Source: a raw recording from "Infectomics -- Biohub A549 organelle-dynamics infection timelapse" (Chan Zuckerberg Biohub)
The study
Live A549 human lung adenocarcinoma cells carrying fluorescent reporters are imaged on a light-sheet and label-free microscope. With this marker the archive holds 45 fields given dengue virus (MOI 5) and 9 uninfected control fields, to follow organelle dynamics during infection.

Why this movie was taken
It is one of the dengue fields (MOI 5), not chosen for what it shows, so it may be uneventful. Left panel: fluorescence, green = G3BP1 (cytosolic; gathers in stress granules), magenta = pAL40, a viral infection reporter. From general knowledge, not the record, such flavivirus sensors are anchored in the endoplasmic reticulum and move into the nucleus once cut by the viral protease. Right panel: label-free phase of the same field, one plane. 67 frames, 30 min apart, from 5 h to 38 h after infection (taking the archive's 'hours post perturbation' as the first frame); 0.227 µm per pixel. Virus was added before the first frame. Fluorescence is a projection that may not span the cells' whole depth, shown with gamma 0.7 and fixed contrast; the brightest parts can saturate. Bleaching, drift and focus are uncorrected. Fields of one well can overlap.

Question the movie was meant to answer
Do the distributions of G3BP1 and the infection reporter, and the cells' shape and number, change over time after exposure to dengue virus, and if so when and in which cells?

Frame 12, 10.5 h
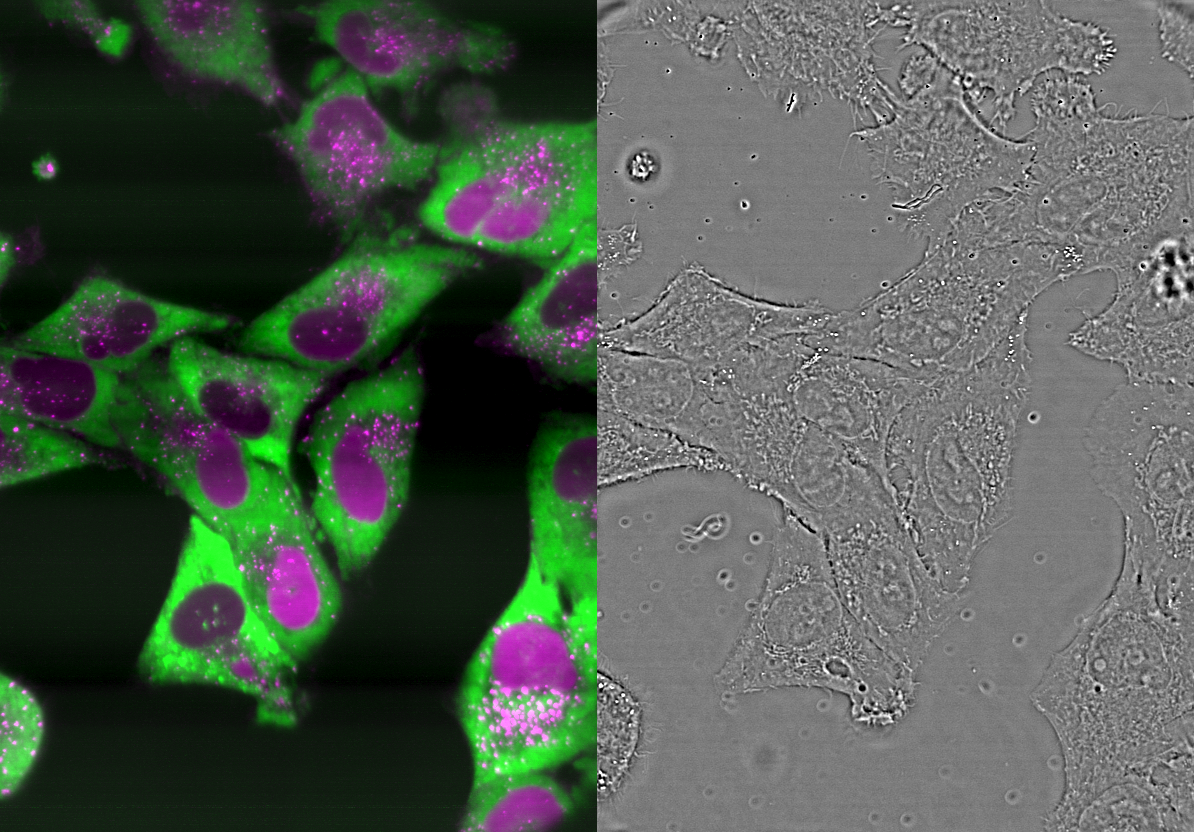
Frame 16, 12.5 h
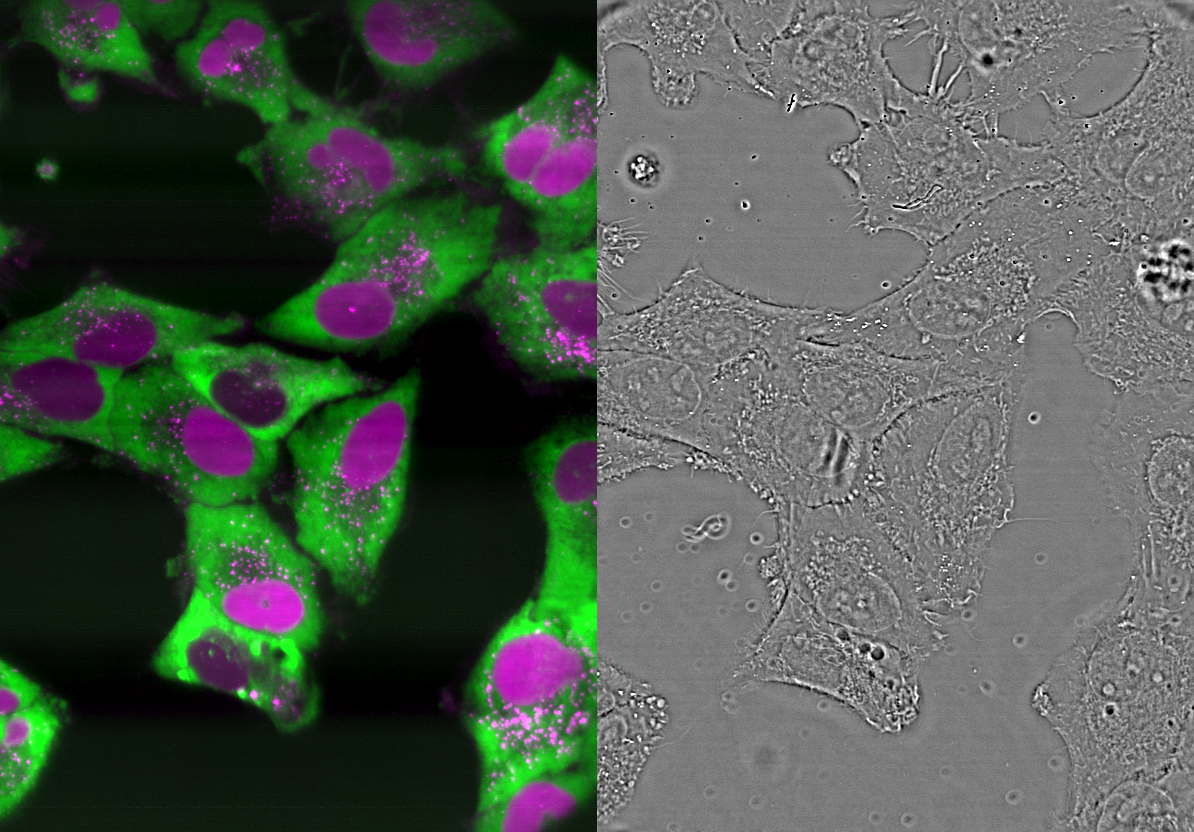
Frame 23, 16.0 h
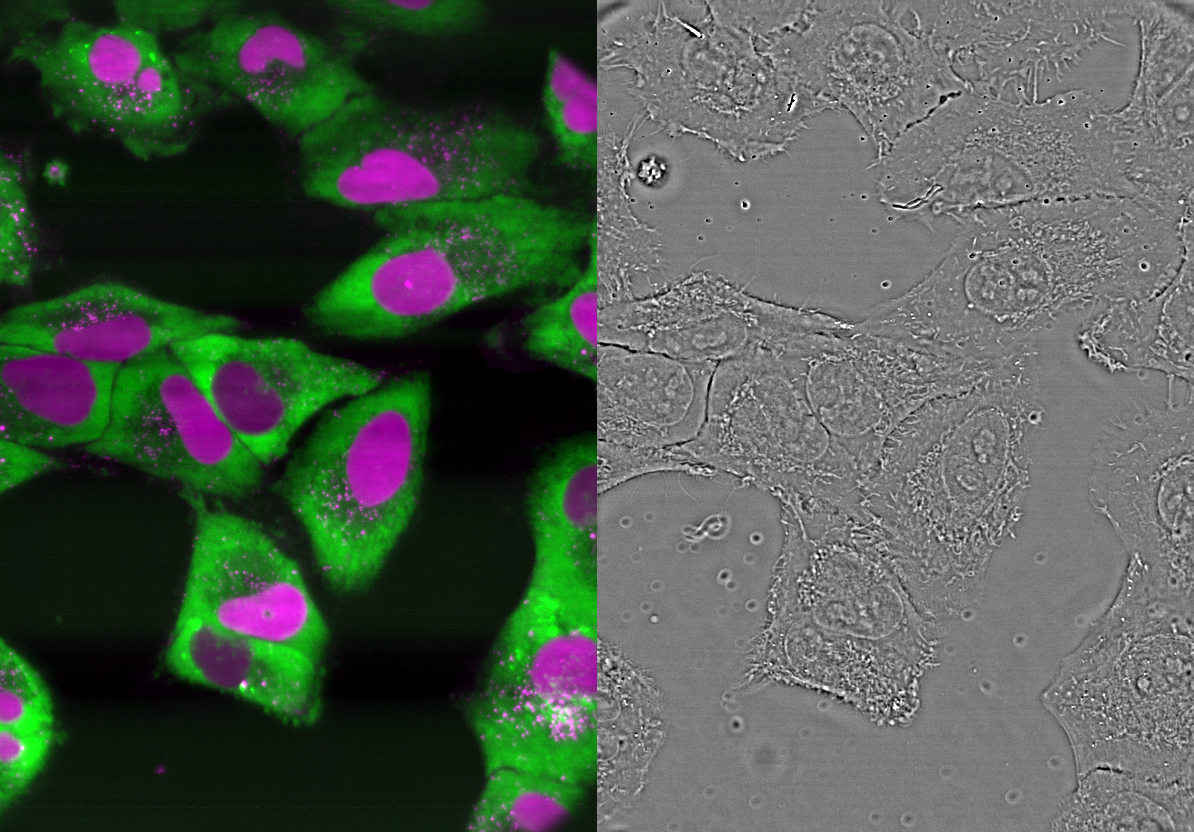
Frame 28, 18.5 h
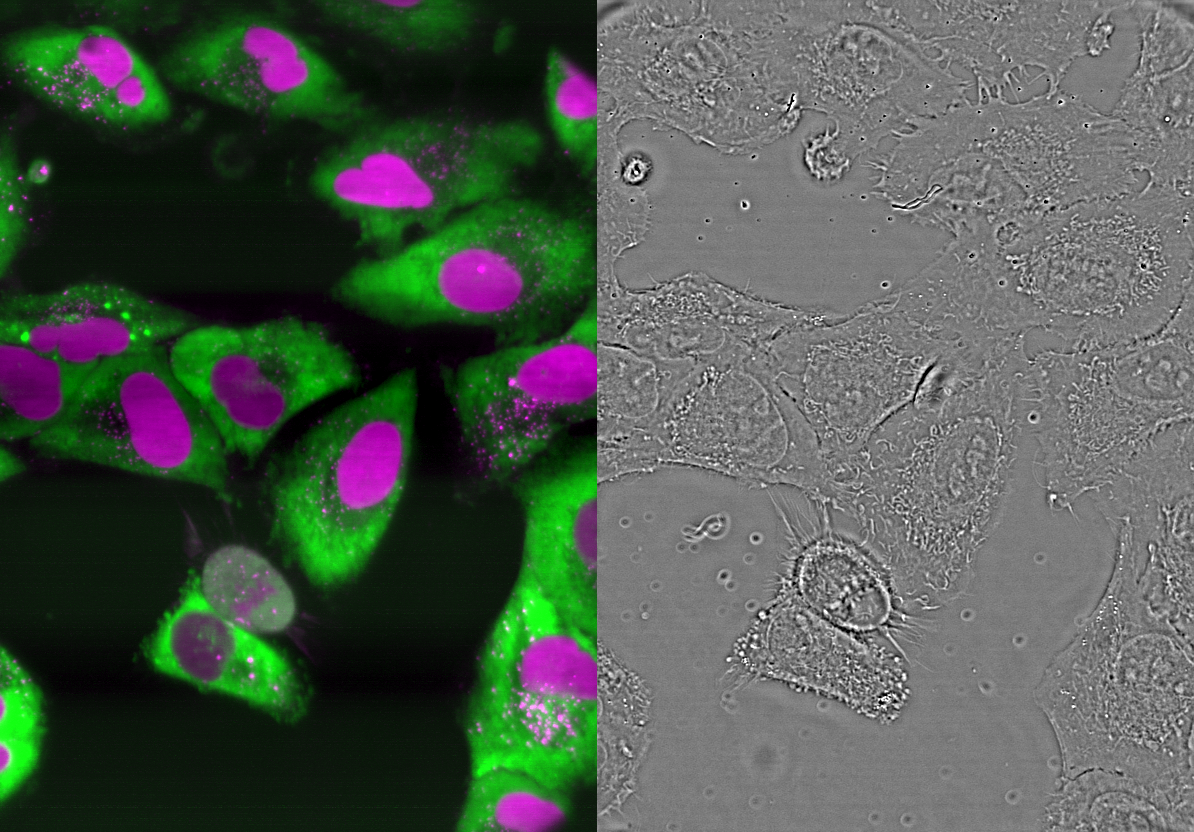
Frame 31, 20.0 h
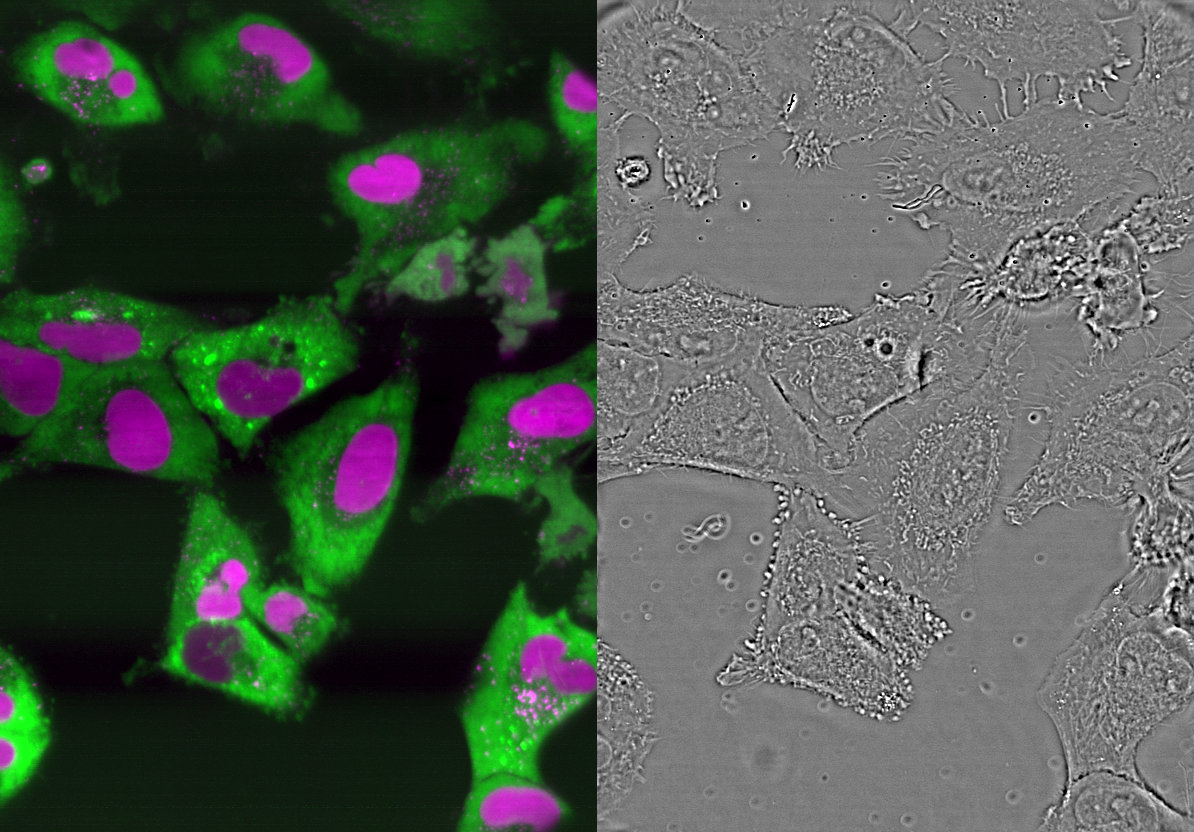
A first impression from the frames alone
G3BP1 granules repeatedly appear close in time to large G3BP1-excluding vacuoles. Seen: the re-spread cell has vacuoles at about 10.5-12 h, and large curved G3BP1 bodies lie beside them at 12.5 h. The wedged cell pairs granules with vacuoles at 19.5-20 h, and again when a big vacuole at 27.5-28 h is followed by granules at 28.5 h. The upper and bright-nucleus cells granulate 1.5 h or less after packed vacuoles clear, and the upper-right cell shows a juxtanuclear G3BP1 mass around and after its vacuolation. Established: other work reports stress granules condensing at damaged endolysosomal membranes. Inference: membrane damage or swelling, not viral RNA alone, may trigger part of this response, which could explain why granules do not track nuclear pAL40. The satellite-body and central cells granulate without obvious vacuoles, so this cannot be the only route.

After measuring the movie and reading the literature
Some cells form granules after foamy vacuoles collapse
Late in dengue infection many lung cells fill with foam-like bubbles that can clear within hours, and in a minority (5 of 14 clearing episodes by count) stress-granule-like dots increase afterwards, but the dots do not sit on the bubbles and no cause was tested.

The first reader saw G3BP1 granules near in time to large vacuoles and proposed membrane damage as a trigger. The vacuoles and granules are real; the trigger is not supported.

The tests that matter came out against a tight link. Onsets of foam and granules coincide no more often than in mismatched cells of the same movie. Granules lie no closer to vacuoles than other cytoplasm at the same distance from the nucleus: 440 observations in 19 cells, 20% vs 19% within 4 px. Counts before foam and after clearing do not differ significantly from neighbours (p=0.11; 3 of 12 gain). Membrane damage itself could not be tested, having no marker here.

What is seen: late in infection cells fill with foam that excludes G3BP1, and many clear it within hours. In the wedged cell granules appear at the frame when large vacuoles shrink; in the bright-nucleus cell they follow clearing. Yet the wedged cell's first granules precede its holes, and in the re-spread cell both appear together.

Granule density rises in 4 of 4 dengue fields and in 0 of 2 controls; vacuole signal rises about three- to four-fold in dengue, and 1.6-fold in one control. Debris contributes to this.

Aligned on the end of foam, strict granule counts rise 1-3 h later (+2.9 vs -0.8 in neighbours, p=0.005), with a clear gain in 5 of 14 episodes against 7% expected. By eye 5 of 13 gained granules, two unclear; the positives are in this movie and one other (3 and 2 episodes), with none of five viewed episodes in the remaining two fields. I chose the window after viewing the cells, and a more sensitive detector disagrees (p=0.35). The detrended correlation is positive but rises out to 5 h, so it speaks for slow co-variation.

Projection could have helped: swollen foam cells may push granules out of the imaged depth or hide them, and collapse would reveal them. Phase is a single plane, so contacts elsewhere, or briefer than 30 min, would be missed.

The best reading is two late infection stresses, compartment swelling and G3BP1 condensation, loosely linked in the same cells. The nearest paper I opened shows granules on chemically damaged endolysosomes; here there is virus and no detectable contact. What may be new is limited to granule gains after foam clears in a minority of cells in these fields. The deciding test is scoring clearing and granule onset under rules fixed beforehand in the unopened dengue and control fields, then fast 3D imaging with ER, LAMP1 and galectin-3 markers.

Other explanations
Coincidence of two independent late effects: for, onset timing at chance and before-to-after test p=0.11; against, detrended correlation above its shuffled null. About 0.2.
Vacuole collapse triggers granules: for, wedged cell frames 47-48 and 5 of 14 by strict count; against, post hoc window, sensitive detector disagrees (p=0.35), 0 of 5 viewed episodes in A3 and B1, reversed order in a check. About 0.12.
Imaging effect: the projection may not span the cell depth; foam swells the cell, so existing granules may be hidden or out of depth and re-enter when it collapses. The strict detector may also undercount inside foam. Neither was tested. It could produce the clearing rise, but not the persistent granules or the compartments themselves. About 0.1.
Granules plug damaged membranes: for, published precedent; against, no proximity. Not excluded: contacts shorter than 30 min or outside the single phase plane. About 0.06.
The early re-spread-cell vacuoles lie by ruffles and some hold magenta; they may be macropinosomes or endosomes, unlike late foam (inference).

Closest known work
Nearest opened: PMC10686833 (passages read). After LLOMe, G3BP1 granules form at damaged endolysosomes, maximum at 20 min, about 90% of galectin-3 events G3BP1-associated. Same: G3BP1 condensation linked to endomembranes. Differs: no virus, direct contact, deliberate damage. Left as possibly new: granule increases after foam clearing in some dengue-infected cells, without detectable contact.
PMC6613768 (opened, but keyword passages were only references; abstract): Zika disrupts arsenite-induced stress granules; flaviviruses limit them. Here granules form late.
Not opened, search text only: PMC9555206 (Zika-induced vacuoles, a signature of paraptosis); PMC7508361 (Zika in myoblasts); PMC11599563 (late LAMP-1-positive vacuoles after hypotonicity); PMC7861526 (Usutu virus, eIF2-alpha and stress granules).

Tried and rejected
Onset-to-onset lags, five threshold pairs by five windows: no reliable excess. First relative-contrast detector gave no output, replaced; it responds to foam walls. Two of 22 automatic episodes were dropped after viewing: track 38 as neighbour's foam, track 67 as debris. Several kept episodes lie at the frame edge or touch a neighbour (14, 17, 22, 23, 69, 83). The automatic foam detector missed the wedged cell's few large vacuoles. Control nuclei are mostly not segmented, so controls were compared per area, not per cell. The high early granule count in one control is probably cell edges and blebs, not checked. My first submission wrongly said the upper cell's granules came about 5 h late and named track 98, which I had not viewed; both are corrected here.

